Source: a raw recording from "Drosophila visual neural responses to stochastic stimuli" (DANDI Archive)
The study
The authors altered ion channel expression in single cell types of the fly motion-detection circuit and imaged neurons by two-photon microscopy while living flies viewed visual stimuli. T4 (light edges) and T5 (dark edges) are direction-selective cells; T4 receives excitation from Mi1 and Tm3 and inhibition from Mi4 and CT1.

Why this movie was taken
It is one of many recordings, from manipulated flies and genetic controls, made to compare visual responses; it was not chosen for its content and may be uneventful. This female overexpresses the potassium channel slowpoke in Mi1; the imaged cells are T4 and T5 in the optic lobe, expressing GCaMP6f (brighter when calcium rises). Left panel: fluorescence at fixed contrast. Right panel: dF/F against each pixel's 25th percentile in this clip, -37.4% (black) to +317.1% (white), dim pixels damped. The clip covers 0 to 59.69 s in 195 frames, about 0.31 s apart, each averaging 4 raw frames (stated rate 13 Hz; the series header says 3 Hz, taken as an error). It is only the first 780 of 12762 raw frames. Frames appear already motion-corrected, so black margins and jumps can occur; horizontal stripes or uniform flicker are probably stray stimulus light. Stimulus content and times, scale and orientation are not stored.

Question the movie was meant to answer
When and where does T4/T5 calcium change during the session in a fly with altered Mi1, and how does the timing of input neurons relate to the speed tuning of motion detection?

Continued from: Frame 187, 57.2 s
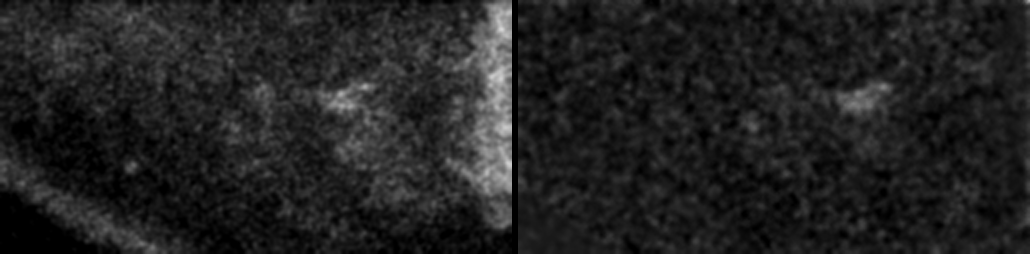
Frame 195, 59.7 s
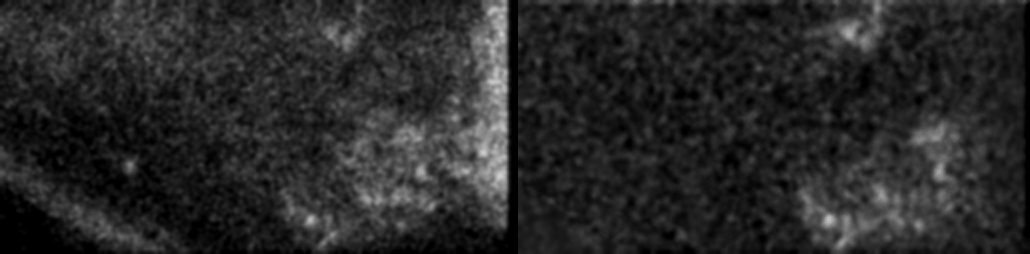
The T4/T5 processes finish one response and then, as the clip ends, another front begins at the neuropil margin and moves inward. The upper patch that outlasted its neighbours holds until 57.5 s and has fallen sharply by 57.8 s, as expected for GCaMP6f decay once input stops.

After a brief lull, broken processes light up along the margin at 59.1 s, a near-saturated bead and a small forked process follow at 59.4 s, and by 59.7 s varicosity-like beads are active deeper toward the bright strip while the first bead dims in place. This is how the crossings at about 11 and 23 s began. Background light is rising again, which would suit a light edge and T4. A patch at the deep field edge builds separately from 58.5 s and does not travel, so it is probably another input.

The landmark spot holds still although a correction margin returns, so movement is a poor explanation for the inward order, which is cut off by the end of the clip. Without a stimulus record, this cannot reveal Slowpoke's effect on Mi1 timing or T4 speed tuning.

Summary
T4 and T5 combine inputs with different timing from neighbouring points in visual space to detect moving light and dark edges. Here GCaMP6f reports their calcium, while Mi1, carrying extra Slowpoke, is unseen. The main events are sweeps of calcium across the retinotopic map. The first runs from the neuropil margin to the deep field edge at 11.4 to 13.8 s, along one band near the bright strip and one farther away, with each site bright for only about 0.6 to 0.9 s. A patchier sweep follows in the same sense at 23.1 to 25.8 s. Two run in the opposite sense: one at 32.6 to 35.4 s, and a short one in the near band at 46.8 to 47.7 s. A fifth starts at the margin at 59.1 s. Fixed tissue barely shifts while activity crosses the field, so movement does not create the sweeps, though it may alter which beads are sharp. Slower, stationary responses occur near 1 to 4, 15 to 19, 28 to 31 and 55 to 57.5 s, and activity is near baseline for most of 37 to 46 s and 48 to 54 s.

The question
Largely yes for when and where, and not for speed tuning. Five other flies from the dataset, including two genetic controls, are active around the same times as the four completed sweeps, and most show a spatial order, so a shared visual stimulus is the likely cause. Stray light rises during the first and third sweeps and falls during the second and fourth. These were therefore probably light edges and dark edges respectively, favouring T4 and then T5 (PMC5582866). Mi1 feeds T4 directly, whereas T5's main inputs are Tm1, Tm2, Tm4, Tm9 and CT1 (PMC12548851), so the first and third sweeps are the most relevant to the manipulation. The first and third crossings take similar times, about 2.5 s, but edge speed, scale, matched receptive fields and input-neuron recordings are missing. Frames 0.31 s apart are also too coarse for small timing shifts. Slowpoke's effect on Mi1 or T4 timing remains untested, and lobula plate layers cannot be assigned.

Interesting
1. The far band responds most to the two light-associated sweeps and hardly at all to the 46.8 s dark-associated sweep, when the near band is active. The bands may contain different mixtures of T4, T5 or direction subtypes. Low to moderate confidence; test with separate T4 and T5 drivers and edges of known polarity and direction.

2. Several sites stay active for two to four seconds between sweeps without any travel, as at 15 to 19 and 28 to 31 s, and an upper patch outlasts its neighbours by more than a second around 56 s. Most of the other recordings show little local activity at those times, so this may reflect this fly's state, local spontaneous input or altered circuitry. Low confidence; test across more flies with behavioural video and in darkness.

3. The landmark spot dims at 32.9 to 33.8 s, during the third sweep, with correction margins in the image. The edge may have made the fly move, shifting the brain while the cells respond. Low confidence; test with a calcium-insensitive red marker and behavioural video.

